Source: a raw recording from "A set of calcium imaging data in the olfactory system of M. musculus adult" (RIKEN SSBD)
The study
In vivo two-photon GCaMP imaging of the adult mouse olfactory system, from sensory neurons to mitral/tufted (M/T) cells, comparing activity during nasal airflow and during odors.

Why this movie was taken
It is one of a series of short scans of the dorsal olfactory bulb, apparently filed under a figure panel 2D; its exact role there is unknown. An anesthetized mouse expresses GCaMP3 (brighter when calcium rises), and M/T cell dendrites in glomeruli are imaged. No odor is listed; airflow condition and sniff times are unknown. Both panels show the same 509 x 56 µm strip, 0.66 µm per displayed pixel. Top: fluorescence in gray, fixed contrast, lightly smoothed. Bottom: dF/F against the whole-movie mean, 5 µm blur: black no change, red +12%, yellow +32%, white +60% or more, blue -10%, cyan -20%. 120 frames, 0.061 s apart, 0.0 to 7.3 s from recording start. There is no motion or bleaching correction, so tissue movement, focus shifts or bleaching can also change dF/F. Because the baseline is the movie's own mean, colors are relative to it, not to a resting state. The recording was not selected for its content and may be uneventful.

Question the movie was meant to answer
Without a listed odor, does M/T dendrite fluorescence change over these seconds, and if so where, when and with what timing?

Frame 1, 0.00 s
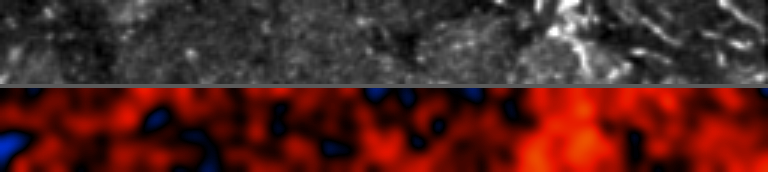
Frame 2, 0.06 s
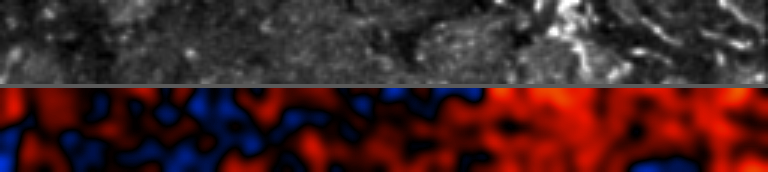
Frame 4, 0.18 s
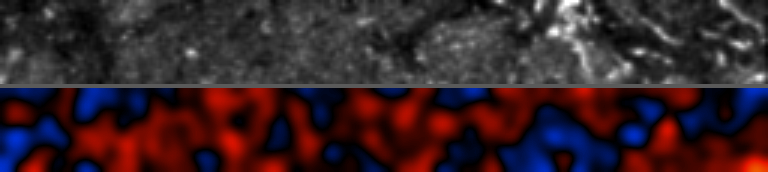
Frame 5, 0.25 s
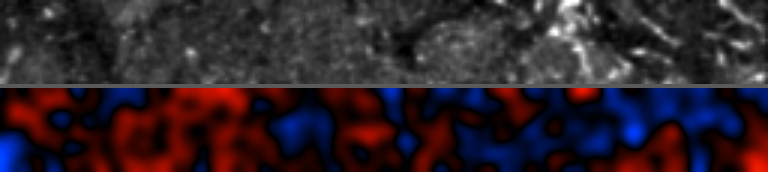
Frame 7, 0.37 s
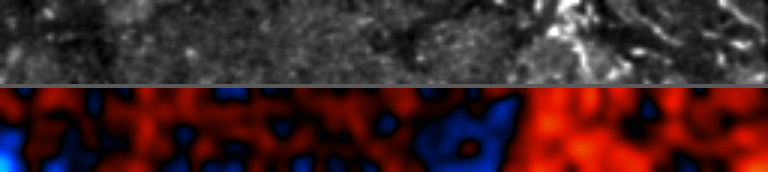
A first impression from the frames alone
A regular ~2.9 per second rhythm fills one glomerulus without a listed odor and often stops at its edge. Seen: the tuft and trunk rise and fall throughout, with highs about 0.345 s apart. At 0.37 s the tuft is about 12% above its mean while the adjoining glomerulus is slightly below, with a sharp border. Known: M/T cells can lock to breathing without odor in anesthetized mice. Inference: breath-paced input to one receptor's glomerulus fits best. The gaps between dendrites brighten by a similar fraction and a tiny sideways movement shares the rhythm, so focus movement is not excluded.

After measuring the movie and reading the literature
Breath-like pulsing strongest in one smell-map unit
With no odor listed, part of the mouse brain's smell map brightens and dims about 2.9 times a second, most strongly within one unit and more weakly in most of its surroundings, as expected if breathing drives the units unequally, although breathing itself was not recorded.

Each olfactory glomerulus serves one receptor type, and breathing alone can drive it. What could not be tested comes first: there is no breathing trace, airflow block, inert label or depth stack, so breathing as pacemaker and airflow as source are inferred.

What is seen is a strong rhythm. The trunk-bearing tuft peaks every 0.345 s (SD 0.030 s, 20 peaks), with a fit amplitude of 12.9% against a noise maximum of 1.8%.

It is not confined to that glomerulus: 24 of 30 grid tiles carry it. Its size does step at the border, the tuft pulsing 2.4 times [1.9, 3.2] as strongly as its neighbor. The neighbor is at or below its mean at 7 of 20 tuft peaks, but a neighbor that always follows at fixed smaller gain, with its own noise, gives 5 [2, 10]. 'Often stops at its edge' is thus an impression from selected frames of a noisier, weaker, 23 ms later signal.

Focus movement is the main rival. A left region and two bright left spots show no rhythm above noise, so a change shared by the field is excluded. In-plane shift predicts at most 0.45% in this movie, and tuft pixels brighten by nearly equal fractions. Against this reading, tissue moves 0.11 um with the rhythm, gaps between dendrites brighten like the dendrites, and fine contrast falls 1.9% at the bright phase. Local depth movement could contribute.

Phase shifts by 2.0 ms per scanned line in the tuft, fitting a truly slow rhythm and not an aliased heartbeat. Measurements used the gray panel, so the dF/F blur and baseline did not create the result.

Both testable other movies pulse, at 2.80 and 2.68 Hz, in 24 and 28 of 30 tiles. In movie 71, territories differ by 70 ms [61, 80] while two glomeruli coincide, unlike one breathing movement. However, the late zone there is the dimmest tissue, so it may not be dendritic calcium. Movie 79 lacks sharp borders.

Breathing-paced M/T calcium is the best explanation for this tuft (about 0.85). The nearest paper opened reports anesthetized breathing at 2-4 Hz and baseline sniff-locking in 90.2% of sensory glomeruli and 67.5% of tufted cells. Another reports each inhalation driving M/T fluorescence. The likely source paper could not be opened. Nothing new is established; this is an example of known biology.

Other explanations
Breathing-locked depth (focus) movement as main cause in the tuft: 0.10. For: locked motion, gap brightening, contrast change, widespread rhythm in 79. Against: still bright structures at left, step at glomerular edge, two-phase pattern in 71. Could add several percent; local depth movement is untestable here.
Hemodynamic or vessel pulsation: 0.04. For: dim late zone in 71. Against: 27% tuft swings within one glomerulus; slope excludes aliased heartbeat.
Airflow-independent bulb oscillator (e.g. tufted-cell bursting): about 0.05, within calcium but not breathing; part of neither 0.85 nor the rivals above is able to exclude it without a breathing trace.
Residual odor rather than pressure: not separable.
Laser, detector or display flicker: below 0.01; some regions stay flat.

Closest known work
Nearest opened: PMC7378796 (passages). Same: two-photon GCaMP, anesthetized mice, baseline sniff-locking without odor; 90.2% of sensory-terminal glomeruli lock (inhalation-triggered), 67.5% of tufted and 17.8% of mitral cells. Differs: GCaMP6f, sensory terminals and somata rather than M/T tufts, airflow recorded.
PMC3610170 (passages). Same: M/T calcium locked to respiration, each inhalation giving a response in anesthetized mice; bulb-wide modulation. Differs: GCaMP2, mostly widefield, slower breathing.
PMC6597857 (passages). Same: M/T patterning by clean-air inhalation; calls respiratory patterning without odor well documented. Differs: artificial inhalation, cell bodies, 9.5% of superficial tufted cells responding.
PMC5179112, abstract opening only: bulb activity follows respiration without odor.
Iwata 2017: not opened.
Left as new: nothing established; only the 2.4-fold border step in this particular M/T tuft is an added example.

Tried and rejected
Independent gain between neighbors: rejected as unsupported, fixed gain plus noise reproduces r and the 7 of 20 count. Aliased heartbeat: rejected by phase slope. Trunk-tuft lag: scan delay; trunk versus right dendrites on equal rows -1 ms [-6, 5]. In-plane motion: at most 0.45% in this movie; regressing motion out lowers tuft amplitude from 13.0% to 9.8%, but this also removes true signal at the same frequency. Bleaching: 5-9% loss in tuft, trunk and left regions, up to 14.5% between dendrites, detrended. Saturation 0.05% of pixels; no repeated frames. Contrast as a focus test: inconclusive. DISPLAY PROCESSING: the gray panel was measured, with gamma inverted, instead of the colored dF/F, so its blur and own-mean baseline cannot create the rhythm or step. Light smoothing and unknown detector offset remain: offset changes percentages, not frequency. The color panel's own-mean baseline and selected frames help create the 'stops at the edge' impression.

